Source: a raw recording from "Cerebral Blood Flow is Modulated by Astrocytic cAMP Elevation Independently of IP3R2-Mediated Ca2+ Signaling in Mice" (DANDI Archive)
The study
The authors ask whether a rise in astrocyte cAMP changes blood vessel diameter in mouse cortex, and whether this needs calcium release through the IP3 receptor type 2. bPAC, a bacterial enzyme that makes cAMP under blue light, is expressed in cortical astrocytes by AAV.

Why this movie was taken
It is one of many recordings that image astrocyte cAMP, astrocyte calcium or blood plasma; control mice, IP3R2 knockouts, startle and whisker stimulation serve as comparisons. Here a 10-week female C57BL/6j bPAC mouse under ketamine-xylazine is filmed from above with a one-photon macroscope over somatosensory cortex. A red astrocytic calcium indicator brightens as calcium rises; vessels are dark and single cells are not resolved. Left: fluorescence, fixed contrast. Right: smoothed change from the first 14 s (mid-grey none, white brighter, black dimmer; ±38.2%). Blue light is on from 14.2 to 15.2 s; an even flash then is light leaking into the camera. The clip is an excerpt lasting 89.4 s: 150 frames, each averaging three raw frames taken at 5 Hz (about 0.6 s per frame). Motion and bleaching are uncorrected; blood volume, movement and bleaching also alter brightness. Scale not recorded.

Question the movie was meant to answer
Does astrocyte calcium signal or vessel appearance change after the blue-light pulse, and if so when, where and in which direction?

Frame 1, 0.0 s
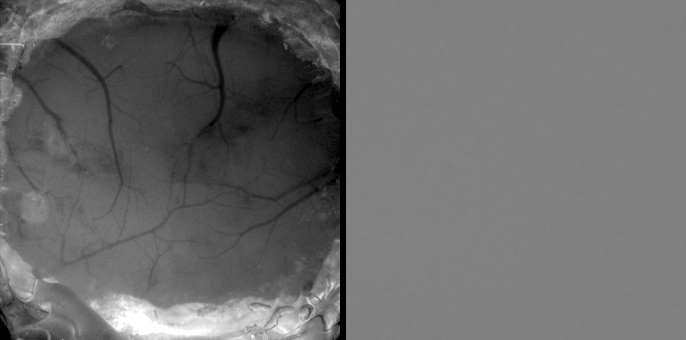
Astrocytes tile this patch of somatosensory cortex, each sending fine processes to synapses and endfeet that wrap arterioles, capillaries and veins, so they are well placed to link local activity to blood flow. Their calcium normally rises when receptors such as those for noradrenaline drive IP3 production and IP3R2 releases calcium from the endoplasmic reticulum. cAMP is a second, partly separate messenger, normally made downstream of Gs-coupled receptors. Here bPAC will bypass those receptors: one second of blue light should make cAMP directly inside astrocytes, testing whether cAMP alone alters their calcium or the vessels' calibre, which is set by mural smooth muscle and pericytes.

At this moment the light is off and the tissue is at rest. The parenchyma gives a diffuse glow, the pooled resting calcium-indicator signal of many astrocytes, while surface vessels stand out as dark branching trunks because blood absorbs light and carries no indicator. The thick tapering trunks are probably draining veins and the thinner branching ones may include arteries, but shape alone cannot settle it. The change map is almost uniform, so no patch departs visibly from baseline. Ketamine-xylazine probably helps keep it quiet, since xylazine suppresses noradrenaline release.

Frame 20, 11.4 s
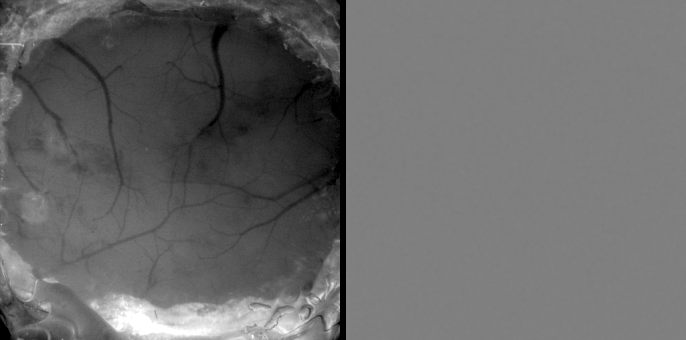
The astrocyte network stays at rest through these 11 s: pooled calcium signal holds at its starting level across the cortex, and the dark vessel trunks and branches keep the same course and apparent width. The change map remains flat, with no patch, wave or vessel outline emerging, though its reference is the average of this same period, so it would mainly reveal fluctuations rather than the resting level itself.

Small calcium events confined to single astrocytes or their processes could still be happening; summed over many cells at this resolution they would cancel out. What is absent is a synchronous rise across many astrocytes, such as noradrenaline release triggers in awake mice during startle. The steadiness also argues against strong bleaching or drift so far. Any abrupt, widespread departure after the blue light will therefore stand out, although a single untreated stretch this short cannot exclude a rare spontaneous event.

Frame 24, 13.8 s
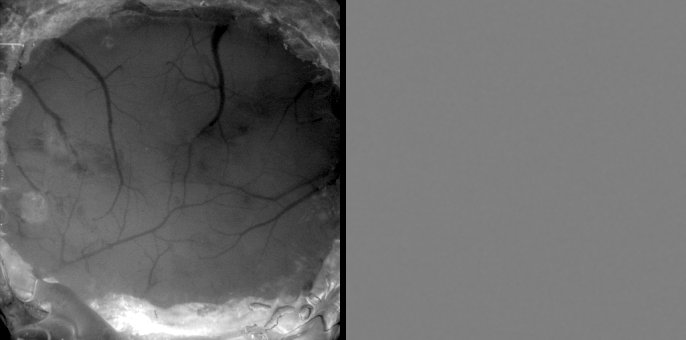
The astrocytes and vessels remain at rest up to the last moment before the blue light: pooled calcium signal has not departed from baseline anywhere in the cortex, and the vessel trunks and branches keep their apparent width, so mural-cell tone is probably steady at this scale.

This also bears on bPAC itself. Its flavin-binding light sensor absorbs blue, and the longer-wavelength light used to excite a red indicator should barely activate it, which is why the two can be combined. The flat change map fits that, since imaging is producing no progressive calcium or vascular response. It cannot show that cAMP is at its natural level, because cAMP is not measured here and any constant dark activity of bPAC would already be part of the baseline.

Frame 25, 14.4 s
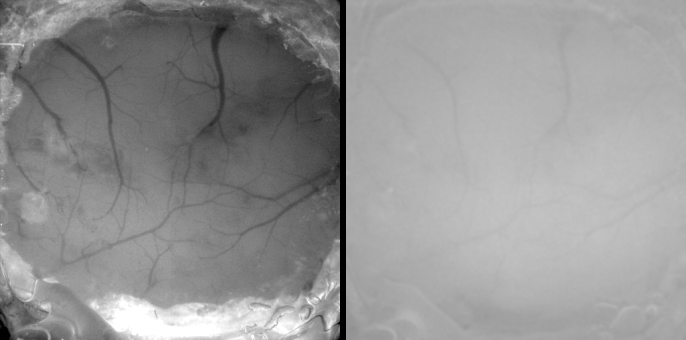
The blue pulse has just begun, so bPAC in the astrocytes should now be switching on: its flavin absorbs the light, the attached cyclase domain changes shape, and cytosolic ATP is converted to cAMP. In other work, bPAC starts within a fraction of a second and stays active for some tens of seconds after the light goes off, so cAMP should outlast this short pulse.

None of that can be read from the sudden brightening. It appears within one frame across the whole cortex and also over the non-cortical rim of the window, where a calcium rise in cortical astrocytes could not occur, so it is blue light leaking into the camera. The vessels brighten less than the parenchyma, probably because haemoglobin absorbs blue strongly. Their trunks keep the same course and apparent width, so there is no sign of dilation or constriction yet. An astrocyte calcium response beginning now would be hidden under the leak.

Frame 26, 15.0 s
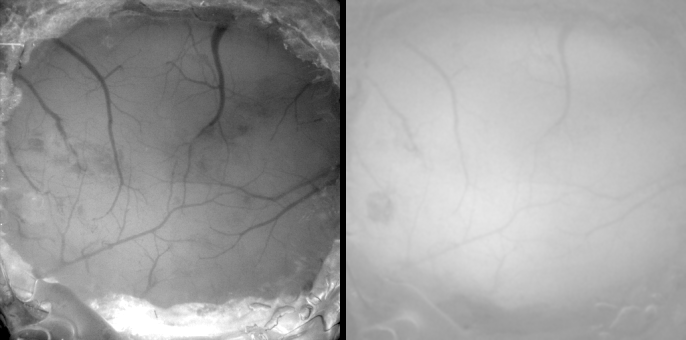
The cortex is now gaining indicator signal beyond the first flash: the rise has grown to about 30% over the middle of the window, while the non-cortical rim has stopped gaining and slips slightly. Part of the rise therefore probably comes from the astrocytes' own indicator. Growth is largest in the middle and smallest on the far side. Vessel trunks, which hold no indicator, and one rounded patch lag behind their surroundings. The patch may contain fewer labelled astrocytes or more background fluorescence.

Whether this is calcium remains open. cAMP would have to act through PKA, Epac or released transmitters to raise calcium, which usually takes seconds, whereas this rise is only about a second old and forms a smooth field with no sharp front. Blue light can also directly brighten some red calcium indicators without any calcium change (PMC4846379). In a control mouse of the same study, though, 3 s of blue light lifted cortex and rim alike by about 11% with almost no build-up, so growth confined to the cortex is not explained by leak alone.

The trunks keep the same apparent width, so their sharper outlines in the change map reflect brighter parenchyma, with no visible dilation or constriction.

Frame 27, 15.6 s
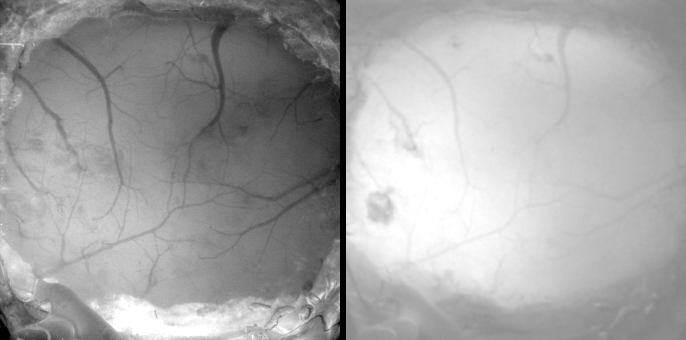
Astrocyte indicator signal is now climbing further over most of the cortex although the blue light has gone off, to about 38% above rest beside the rounded patch and 28% mid-window. Only the far side dips, as it loses more leaked light than it gains in signal. The non-cortical rim falls only to about 8% above rest, probably because light from the responding cortex scatters onto it. Growth in darkness favours a real calcium increase. In a control mouse of the study, cortex returned to within 1% of rest in the first dark frame even after 3 s of blue light, so direct brightening of the indicator is an unlikely cause, although one control animal cannot exclude it.

The strongest response has shifted from mid-window to the side nearest the patch, with no sharp front. That shift took under a second over a large part of the window, probably too fast for a calcium wave passing between astrocytes. Many astrocytes are more likely responding together to their own bPAC, graded by expression or light dose. The patch and smaller spots beside vessels lag more clearly, probably from sparse indicator or overlying unlabelled tissue.

cAMP could raise calcium through PKA or Epac, but this frame cannot identify the route or test IP3R2. The trunks show no visible change in width, so any calibre response has yet to appear at this scale.

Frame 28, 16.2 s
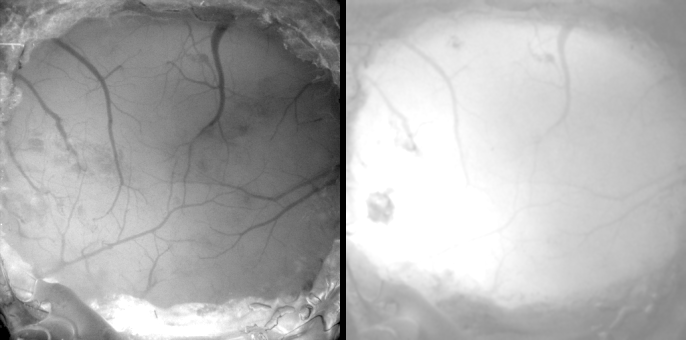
The astrocytes are still gaining calcium-indicator signal about a second after the blue light ended, reaching roughly 43% above rest beside the rounded patch and 31% mid-window. The non-cortical rim rises again too, to about 10 to 13%, although no blue light is left to leak, so its glow is probably scattered from the responding cortex. A second successive rise in darkness strengthens the case for a real calcium increase. So does another recording of this mouse, in which 200 ms of blue light was followed by a still larger rise, more than 2 s after the light. bPAC probably remains active, so cAMP may still be accumulating. In cultured astrocytes, Gs-type light stimulation raised calcium through adenylate cyclase and phospholipase C, largely by way of released ATP (PMC4169180), but this movie cannot identify the route.

The whole cortex rises together, keeping the same gradient. The strongest region beside the patch seems to expand, but this is mainly the display limit being reached over more tissue, not a calcium wave. The patch brightens too, so it probably holds some indicator or receives scattered light.

Vessels fade from the change map there for the same display reason. In the raw view their trunks keep the same apparent width, so no dilation or constriction is visible yet.

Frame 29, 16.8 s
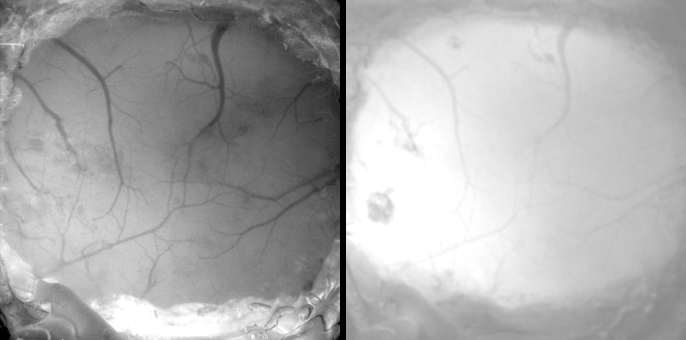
The astrocytes' calcium-indicator signal has stopped climbing and begun to fall, about 1.6 s after the blue light ended. The near-maximal region beside the rounded patch shrinks, and fine vessel branches reappear in the change map around its edge. The raw view, which is not saturated there, shows the same turn: from about 43% to 41% above rest beside the patch, and from 31% to 29% mid-window. Most of the cortex keeps the same gradient, so this is a turning point shared by strong and weak responders.

If the signal is mainly calcium, pumps returning it to the endoplasmic reticulum or out of the cell may now outpace its entry and release. bPAC probably stays active for longer, so calcium would not simply be following cAMP. Light-altered indicator relaxing in the dark would also fall, but it would not have climbed for a second after the light ended.

More light-absorbing blood could add to the dimming, but the trunks keep the same apparent width, with no visible dilation or constriction.

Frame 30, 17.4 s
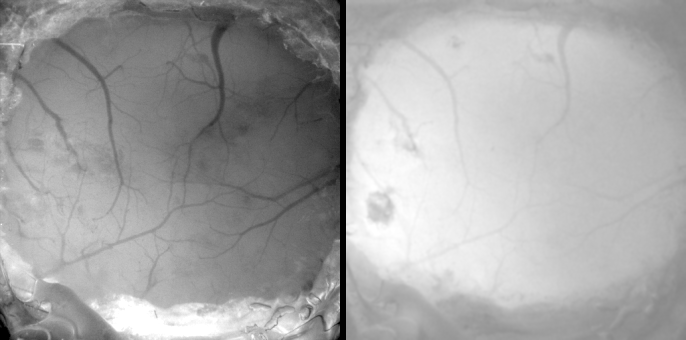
The astrocytes are now losing calcium-indicator signal across the whole cortex, confirming that the turning point was shared. The near-maximal region has shrunk to a remnant around the rounded patch, and more weakly responding cortex has dimmed too, yet the strong-to-weak gradient persists and no front retreats across the tissue. The non-cortical rim dims slightly as well, as expected if its glow is scattered from the cortex.

A simultaneous decline suggests that each astrocyte is clearing its own calcium, probably through endoplasmic-reticulum and plasma-membrane pumps, with the indicator's calcium unbinding adding some delay. Relaxation of light-altered indicator could produce a similar smooth fall, so the decay by itself does not separate the two; the rise in darkness and the control mouse's lack of one favour calcium.

Fine branches reappear because the surrounding signal has dropped back within the display range, not because they have filled or widened. The trunks still show no visible change in calibre, so extra blood is not needed to explain the dimming, though small changes could be missed.

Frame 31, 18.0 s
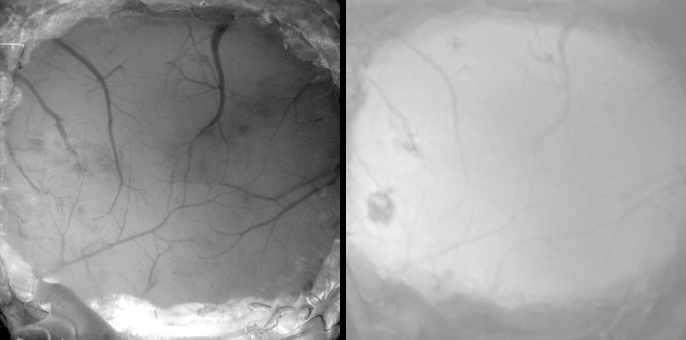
The astrocytes keep losing calcium-indicator signal across the whole cortex, nearly three seconds after the blue light ended. The cortex around the rounded patch has now dropped below the display limit, so its decline can be followed directly. It dims by more than the weakly responding far side, flattening the strong-to-weak gradient without moving it. As a share of the remaining excess, though, the loss is similar everywhere, about 14 to 17% in this step, and the patch dims along with the rest.

A larger fall where the rise was larger is what independent clearance in each astrocyte would give, if pumps remove calcium at a rate that scales with its excess. It argues against a wave withdrawing from cell to cell. The patch keeping pace suggests that its weak signal comes from the same response, either a little indicator of its own or light scattered from neighbours.

Signal remains well above baseline everywhere in the cortex. The trunks and branches keep their apparent width, so if cAMP is acting on mural cells, any calibre change is still too small or too slow to see here.

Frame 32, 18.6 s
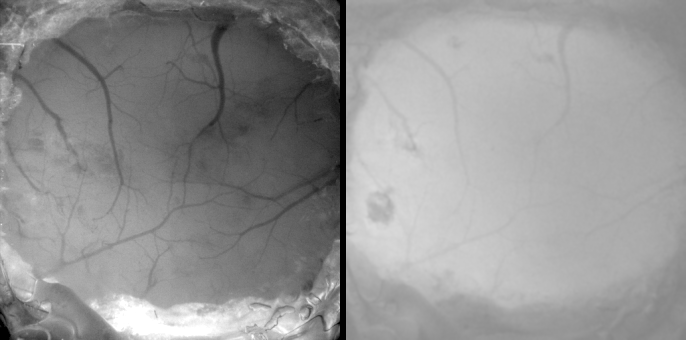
The astrocytes continue to lose calcium-indicator signal together, about 3.4 s after the blue light ended, yet the whole cortex is still well above baseline. The fall is again largest around the rounded patch, where the rise was largest. The patch and the small weak spots beside vessels stand out less because everything is shrinking in proportion, and the differences shrink with it, as expected if those spots simply hold less responsive indicator.

bPAC probably remains active, judging from its decay in other work, so cAMP is likely still raised while this signal falls. If the signal is calcium, its clearance is outpacing whatever drive cAMP provides. Relaxation of light-altered indicator would fall in the same way but remains the weaker explanation, since it does not account for the earlier growth in darkness.

A dilating vessel should add dark margins along its walls in the change map. Instead the vessel outlines soften along with the parenchyma, and the trunks keep their apparent width, so no calibre response is visible yet.

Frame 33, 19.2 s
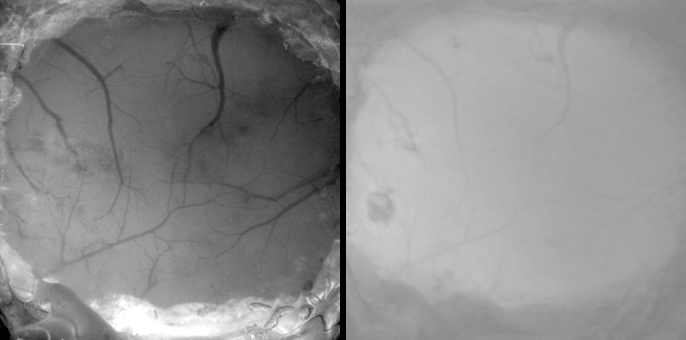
The astrocytes lose more calcium-indicator signal, about 4 s after the blue light ended, with the whole cortex still clearly above baseline: about 19% beside the rounded patch and 10 to 11% on the far side. The fall is smooth, largest around the patch, and again proportionate, with the patch itself losing about a sixth of its remaining excess. No local flare, pause or second rise interrupts it, so there is no sign yet of regenerative release or of astrocytes recruiting one another. Simple clearance of calcium fits.

Timing now says something about the vessels. In ordinary neurovascular coupling, cortical arterioles often begin dilating within one or two seconds of neural activity. Here the trunks and branches stay within about 2% of their resting width, and no dark margins develop along them in the change map, so a large, fast dilation of these surface vessels is unlikely. A slower route from astrocyte cAMP to mural cells remains possible, as do changes in vessels too small to resolve here.

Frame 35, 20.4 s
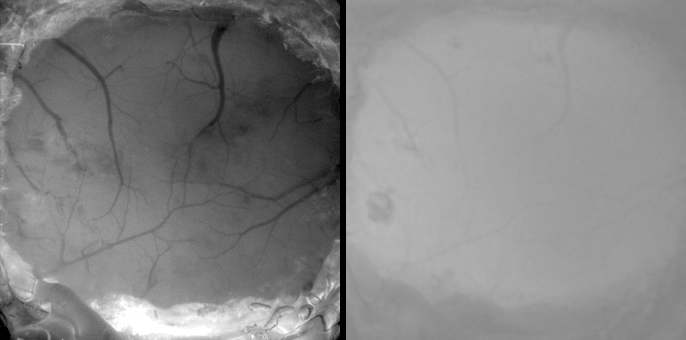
The astrocytes are still losing calcium-indicator signal about five seconds after the blue light ended. The weakly responding far side remains about 8% above rest, more than a third of its peak, and the cortex around the rounded patch, at about 14%, is the brightest remnant. The fall continues across the whole cortex without a pause. If this signal is calcium, pumps are still clearing the excess although bPAC is probably still making cAMP, so raised cAMP alone would not be holding bulk calcium at its peak.

Vessel outlines in the change map are mostly fading as the surrounding parenchyma dims toward them, with no consistent dark margin along the walls. The trunks and branches keep their apparent width, so no dilation or constriction is visible yet.

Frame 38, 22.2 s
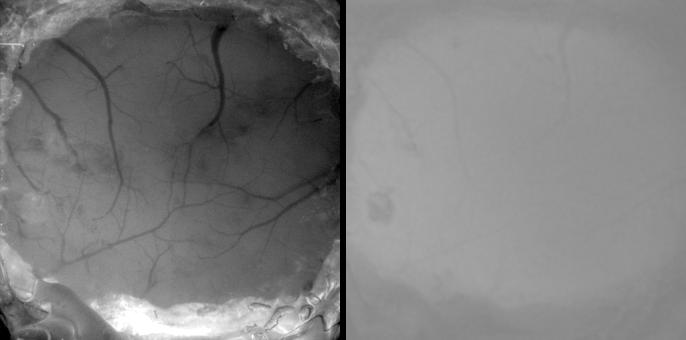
The astrocytes keep shedding calcium-indicator signal, but seven seconds after the blue light ended the cortex is still modestly above baseline: about 11% beside the rounded patch and 5 to 6% on the far side, roughly a quarter of each region's peak. The fall is small at each step, shared by the whole cortex, and still leaves the tissue around the patch brightest.

This tail is probably too long to be only calcium unbinding from the indicator, which in many red indicators takes about a second or less. Calcium itself may be settling slowly, with pumps working against some remaining entry or release while bPAC probably still makes cAMP. Slow relaxation of light-altered indicator would look similar in this phase alone.

Vessel outlines fade as the parenchyma dims toward them. The trunks keep their apparent width and gain no dark margins, so no calibre change is visible. Capillary dilation could add diffuse dimming, but nothing here requires it.

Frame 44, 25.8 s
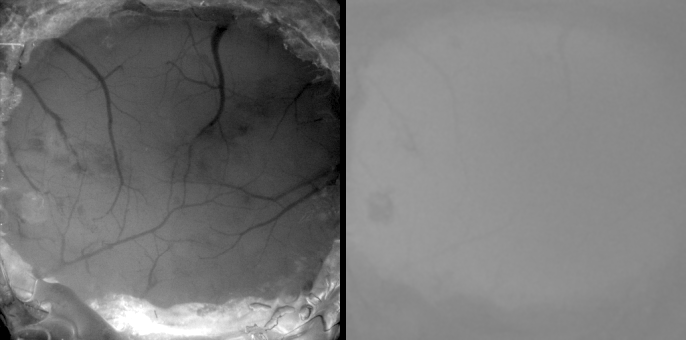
The astrocytes are entering the slow phase of their decline. Calcium-indicator signal falls by about 3% of baseline beside the rounded patch over these 3.6 s, mostly in the first half, compared with about 6% in a single 0.6 s step soon after the peak. About 10 s after the blue light ended, the far side is 3 to 4% above its starting level and cortex around the patch about 8%. The patch still stands out faintly, so its surroundings have not fully recovered.

A fast fall followed by a shallow tail could mean that pumps remove most of the calcium quickly, then work against a weak remaining influx or release, perhaps sustained by cAMP as bPAC winds down. Light-altered indicator relaxing at more than one rate could add to the tail, though the control mouse showed none after 3 s of blue light. No second rise or local flare has appeared.

The vessel trunks keep their apparent width and their outlines stay faint, without dark margins, so even this later window shows no resolvable dilation or constriction.

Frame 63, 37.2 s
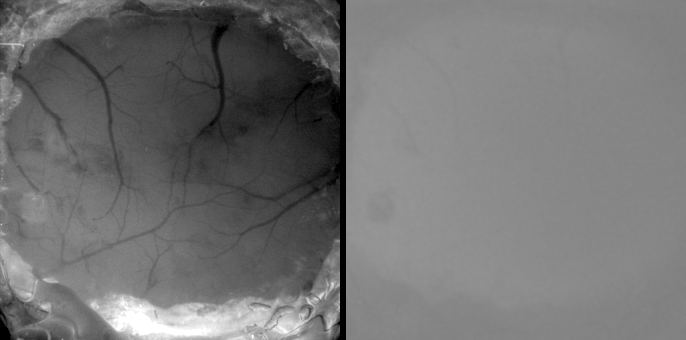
The astrocytes are still on their slow return. Over these 11 s the cortex loses only about 2% more calcium-indicator signal, and 22 s after the blue light ended the far side is about 2% above its starting level. Cortex around the rounded patch remains about 5 to 6% raised, roughly an eighth of its peak, and the patch fades as its surroundings approach rest. The decline is smooth, with no second rise, local flare or undershoot.

bPAC activity is probably well down by now, and phosphodiesterases should be breaking down the remaining cAMP. If the tail is calcium, it may reflect a weak cAMP-supported entry or release that fades as cAMP falls. A little bleaching could help the decline, since the resting cortex was already drifting down very slowly before the pulse.

The vessel trunks keep their apparent width and their change-map outlines fade, without lasting dark margins. A large, delayed calibre change in these surface vessels is therefore not visible so far; a subtle increase in capillary blood could be hidden within the parenchymal dimming.

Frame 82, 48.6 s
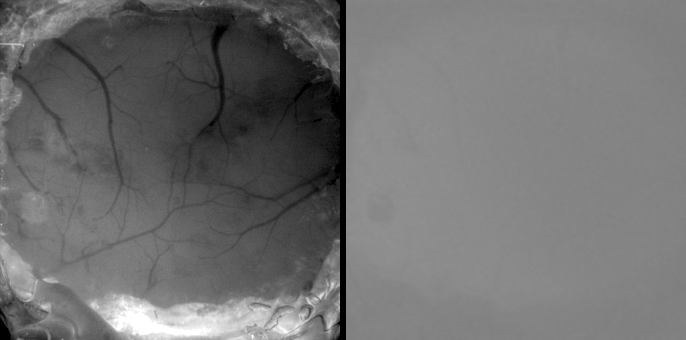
The astrocytes continue their slow return: over these 11 s the pooled calcium-indicator signal falls by about 1.5% of baseline beside the rounded patch and under 1% on the far side. About 33 s after the blue light ended, cortex around the patch is still about 4% raised and the patch stays faintly distinct, while the far side is within about 1.5% of its starting level. No second rise, local flare or undershoot has followed the early peak.

By now bPAC should have largely shut off, with phosphodiesterases lowering cAMP, so most of the calcium drive it could supply is probably gone. The small residue could be calcium held slightly high by remaining cAMP signalling. Uncorrected bleaching makes the exact return to baseline uncertain.

The vessel trunks keep their apparent width and their change-map outlines remain faint, without dark margins. Even half a minute after the pulse, no calibre change in these surface vessels is resolvable.

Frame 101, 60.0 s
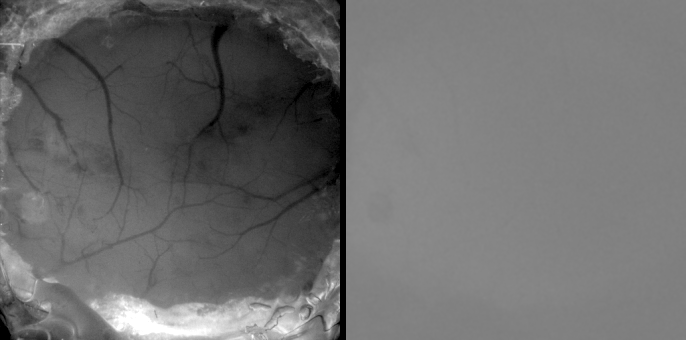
The astrocytes shed about a third of their remaining excess calcium-indicator signal beside the rounded patch and are close to rest 45 s after the blue light ended. A slight dimming is shared across the cortex, and most of it comes in the first half of this interval. The far side has reached its starting level, while cortex around the patch is still about 2 to 3% above it, so the patch remains just visible.

The same region has stayed highest through peak and tail, as expected if bPAC or indicator expression, or light dose, sets each area's response. Calcium returning to its resting set point as cAMP is broken down would fit, and bleaching could supply part of so small a drop: a control mouse's cortex lost a comparable amount over the same stretch without any preceding response.

The vessel trunks keep their apparent width. Their faint outlines in the change map come and go without lasting dark margins, so no late dilation or constriction is resolvable.

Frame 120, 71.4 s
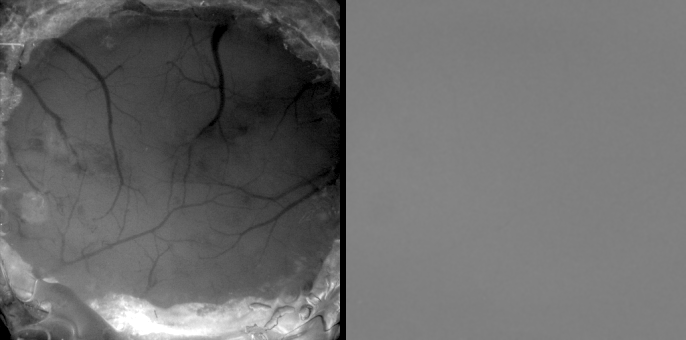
The astrocytes have now essentially returned to their starting calcium-indicator level, 56 s after the blue light ended: almost the whole cortex lies within about 1% of it, slightly above beside the rounded patch and slightly below toward the thickest vessel's origin. The dimming is slight, gradual and shared across the cortex, and the patch blends almost completely into its surroundings in the change map. That patch acts as an internal reference: it responded less, so its fading means the strongly responding tissue beside it has lost nearly all its excess. Equal bleaching of both would not remove the difference, although faster bleaching of indicator-rich cortex could contribute.

Calcium back at its resting set point, with cAMP probably largely broken down by phosphodiesterases, fits this. No second rise has occurred, and the regions below their start are no lower than slow bleaching would put them.

The vessel trunks keep their course and apparent width, and their change-map outlines have nearly vanished. With the parenchyma near baseline, a lasting calibre change should be easier to see, yet none is resolvable.

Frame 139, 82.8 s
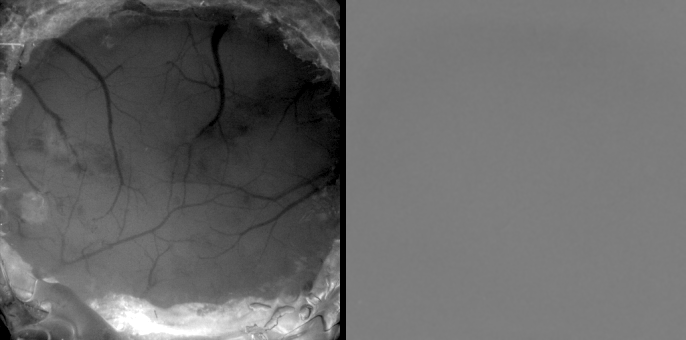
The astrocytes are back at rest 68 s after the blue light ended, and the pooled signal drifts lower still across the cortex. Essentially all of it now sits below its starting level, by about 1% over most of the cortex and about 2% near the thickest vessel's origin. The rounded patch no longer stands apart, so the cortex around it has lost its remaining excess.

A calcium undershoot, from pumps or cAMP-driven extrusion overshooting the set point, would probably be deepest where the rise was largest. At this moment the dip bears no relation to response size, and its depth is no more than the slow drift seen before the pulse would give if it continued, so bleaching explains it most easily. A slight gain in light-absorbing capillary blood is possible, but nothing shows it.

The vessel trunks keep their apparent width, and no vessel outline or dark margin persists in the change map. With the parenchyma near baseline, this is a clear view of calibre, and no lasting dilation or constriction of the surface vessels is resolvable.

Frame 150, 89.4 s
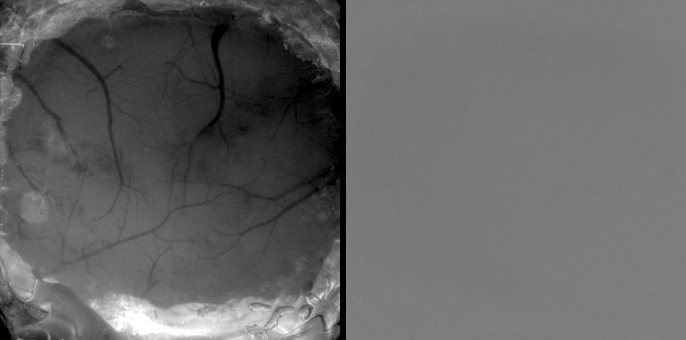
The astrocytes show no new response to the end of the clip, 74 s after the blue light ended, but pooled signal is still falling, to about 2% below its start over the cortex. The loss in these last seconds is largest in the strongly responding cortex around the rounded patch, which has crossed from about 1% to over 2% below its starting level. Bleaching at the pre-pulse pace could account for most of the depth, but the signal is now falling several times faster than that, and most where the response was strongest. The end of the slow calcium tail, a small calcium undershoot, faster bleaching of indicator-rich cortex or extra capillary blood could each contribute.

The whole response was therefore one graded rise within about two seconds and a fast-then-slow return, without a wave or second rise. A calcium transient driven by cAMP fits best. Blue-light brightening of the indicator is unlikely, because a control mouse given 3 s of blue light showed only the leak, although that is one animal.

The vessel trunks stay within about 2% of their resting width, and faint outlines only flicker, so no calibre change is resolvable. Smaller or deeper vessels remain untested.

